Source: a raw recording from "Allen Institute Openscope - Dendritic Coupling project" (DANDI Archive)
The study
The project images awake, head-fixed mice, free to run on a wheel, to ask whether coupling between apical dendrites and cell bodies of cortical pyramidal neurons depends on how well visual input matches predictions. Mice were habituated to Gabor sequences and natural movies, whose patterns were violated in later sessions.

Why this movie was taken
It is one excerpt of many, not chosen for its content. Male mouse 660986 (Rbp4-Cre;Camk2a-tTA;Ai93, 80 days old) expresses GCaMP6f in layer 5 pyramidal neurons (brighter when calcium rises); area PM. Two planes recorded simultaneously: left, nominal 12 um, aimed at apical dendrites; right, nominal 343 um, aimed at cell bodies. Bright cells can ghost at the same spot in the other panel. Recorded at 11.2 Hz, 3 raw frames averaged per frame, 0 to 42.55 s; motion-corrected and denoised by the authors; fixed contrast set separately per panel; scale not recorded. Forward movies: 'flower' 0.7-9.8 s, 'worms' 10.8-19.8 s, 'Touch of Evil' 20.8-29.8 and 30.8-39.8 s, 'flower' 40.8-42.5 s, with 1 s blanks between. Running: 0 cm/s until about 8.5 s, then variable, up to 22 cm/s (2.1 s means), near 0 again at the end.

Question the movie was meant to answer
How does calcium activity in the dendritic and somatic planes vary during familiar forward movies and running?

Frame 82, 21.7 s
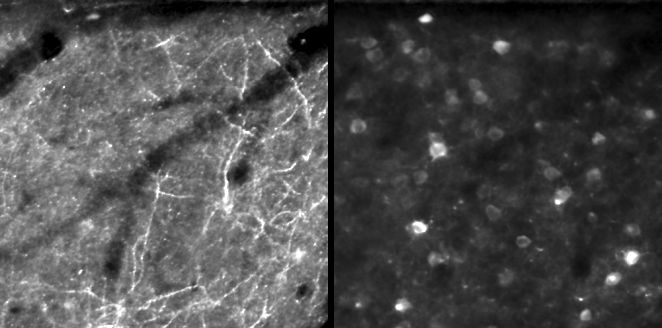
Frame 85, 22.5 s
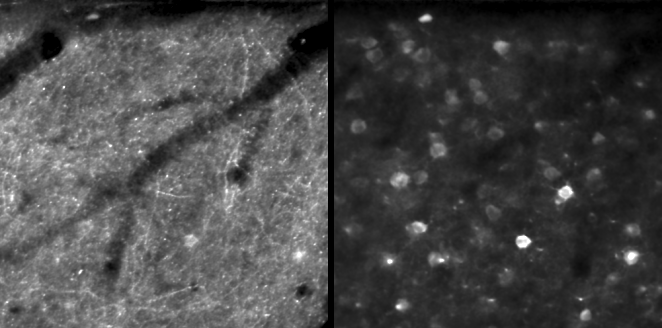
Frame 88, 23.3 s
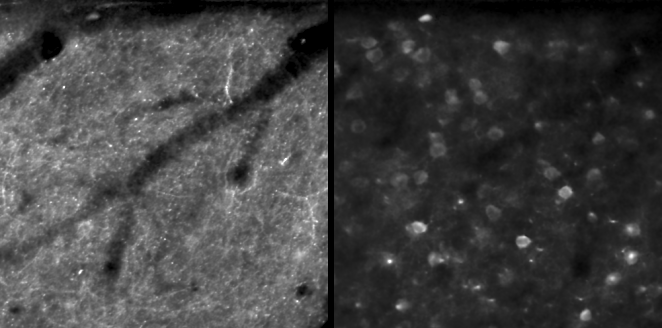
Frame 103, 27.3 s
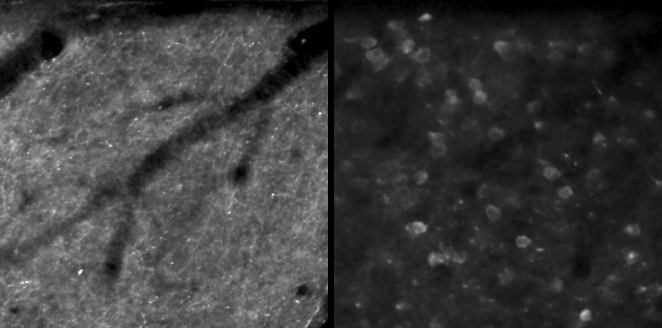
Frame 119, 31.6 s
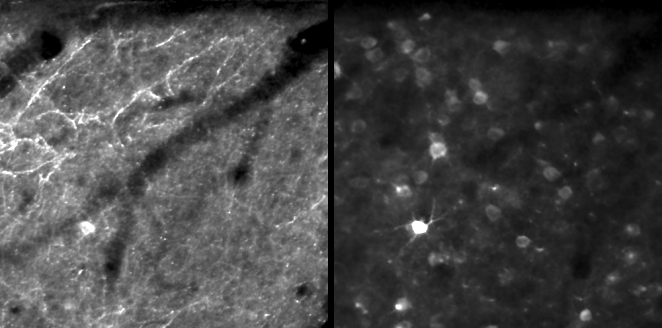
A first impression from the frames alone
Three somata fire again at the same moment of the movie, but the tufts lit with them are almost complementary. At 21.7 s and 31.6 s (frames 82 and 119) the central, lower-flank and lower-edge somata are bright at matching positions and nearly equal latency. The dendrites are not the same: at 21.7 s they fill the lower field and the flank around the descending vessel and largely spare the flank near the corner vessel, whereas at 31.6 s that spared flank is the brightest. So somatic recruitment can repeat with the scene while the superficial pattern changes. Inference: top-down or arousal input may select tufts differently each time (the mouse had nearly stopped before the second showing). More simply, the visible tufts belong to other neurons, many with somata below this plane, which vary from trial to trial. Two showings cannot separate these.

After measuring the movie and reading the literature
Movie scene repeats somata; dendrites differ once
In one mouse, the same three cell bodies lit up together at 4 of 5 starts of one film clip (two of them at all 5) across two days, and the surface dendrites also repeated a recognisable pattern at 4 of 5 starts, with one start at which mostly other dendrites lit up.

The first reader saw three layer 5 cell bodies fire about 0.8 s after both starts of 'Touch of Evil', with different dendrites lit. The pixels bear this out. The central and lower-edge somata repeat closely in size and timing; the flank soma repeats in time but was about 3.5 times weaker at the first showing by its unclipped ghost. The brightest dendrites overlap at chance (2.4% against 2%), though whole maps still correlate weakly (0.23). They are independent rather than complementary.

The useful test was another clip of the same mouse, three days earlier, which shows the same field (aligned image correlation 0.86 and 0.90) and three more starts of the film. Over the five starts all three somata respond at four, two of them at all five, and the trio never fires together in a Gabor clip of that field (0 of 151 windows), where these cells were almost silent. Tufts repeat too. Against a template of the other showings, four tuft maps reach 0.52-0.69 and the five somatic maps 0.55-0.80, above all 78 random windows. So the general claim that somata repeat while tufts do not fails for this mouse.

The exception is the start at 20.8 s. The usual tuft pixels rise to about a fifth to a quarter of their size at the other starts, and another set, almost silent at the other four, lights strongly. The usual pattern is weak, not absent (r 0.25, just above the random maximum of 0.24). The soma plane changed as well, though mildly: 12 regions fired at that start only, against one to six at the others, and they lie to the right but not low, so they match the unusual dendrites only loosely. Some may simply be poorly visible in the other session.

Why the dendrites changed is untested. Other neurons firing, many outside the imaged soma plane, is the simplest account. A weak burst failing to reach the tuft, as known in V1 layer 5 (PMC6974354), may add to it, but the flank cell's candidate tuft does not follow soma size by one rule, and it is contaminated. Switching of tufts in unchanged cells is not excluded. Running and the preceding clip do not sort the patterns.

Could processing have made this? Three raw frames were averaged and the authors denoised the data. That can blur onsets below 0.27 s and clip the flank soma, but would not move activity between dendrites; motion is under 0.3 px. The excerpting matters more: it leaves five starts of a longer session.

Nearest known is PMC8397750: somata in V1 answer this same film in time-locked episodes of varying gain. What is added is layer 5 of area PM, with the tuft plane seen at the same time, in one mouse. In a second mouse's clip somata repeated and tufts barely did, in a dim panel.

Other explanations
1. The visible tufts belong mainly to neurons with somata outside the soma plane, varying from trial to trial. Compatible with the best explanation and not separable from it here. FOR: soma plane only mildly unusual (r 0.55). AGAINST as pure random variation: tufts repeat at 4 of 5 starts. About 20% as the sole account.
2. Same-cell decoupling: top-down or arousal input selects tufts while the somata stay the same. FOR: two smaller flank events had more putative tuft signal than the 20.8 s event; the other-mouse ToE clip has high somatic and low tuft similarity. AGAINST: flank cell about 3.5 times weaker at 20.8 s by its ghost; the central-cell seed found a neighbour's dendrite. About 10%.
3. Running. Listed 2.1 s means are about 8 and 9 cm/s around the two responses, with near-stop only before the second. The other session ran at 23-46 cm/s yet shares the 30.8 s tuft pattern. Pupil and eye position not available. About 3%.
4. Preceding clip. 20.8 s follows 'worms', but so does 40.8 s in the other session, which has the usual tufts. About 1%.
5. Motion, focus, ghosts. Shift <=0.3 px, ghosts masked; same-spot spread between planes is about 5% (slope 0.054-0.058). About 1%.

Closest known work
Nearest: PMC8397750 (opened, passages). Mouse V1 layer 2/3 somata respond to repeated 'Touch of Evil' in episodes precise in movie time but varying in gain over weeks. Same: movie-locked somatic episodes, stable over days. Differs: V1, layer 2/3, no dendrites. Left as new: area PM, layer 5, and repeatable tuft-plane pattern at 4 of 5 starts with one exception, in one mouse.
PMC6974354 (opened, passages): V1 layer 5; nearly all tuft events are seen in the soma, about 40% of somatic events attenuate in an amplitude- and distance-dependent way, independent of visual stimulation and running. Same: would explain a weak burst with a dark tuft. Differs: same-cell pairs, no scene repeats, GCaMP6s.
PMC10860604 (opened, passages): somata and distal dendrites evolve differently over days for Gabor violations. Differs: stimulus, area, separate recordings.
PMC8397766, PMC10192216 (abstracts only): drift of natural-movie responses; related dataset.

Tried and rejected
1. Central soma as seed outside ToE starts gave a strong horizontal dendrite, but frames 70-72 of the other session show a separate elongated object beside that soma: probably a neighbour's tuft, so not evidence of decoupling.
2. NMF of the tuft plane (22 parts) mixed several neurons at each ToE start; not used for identity.
3. Soma-seeded tuft maps agreed poorly between sessions (r 0.13-0.25).
4. Strict complementarity rejected: overlap at chance, map correlation positive.
5. My own first claim that the extra ROIs were 'right and lower' was narrowed to 'right'. My wording 'usual tufts stayed dark' was narrowed to 'weak' (r 0.25).
6. Matched-lag similarity of the two main showings: tuft up to 0.36, soma up to 0.55 (off-lag 95% 0.25 and 0.38), so most tuft lags are not above chance.

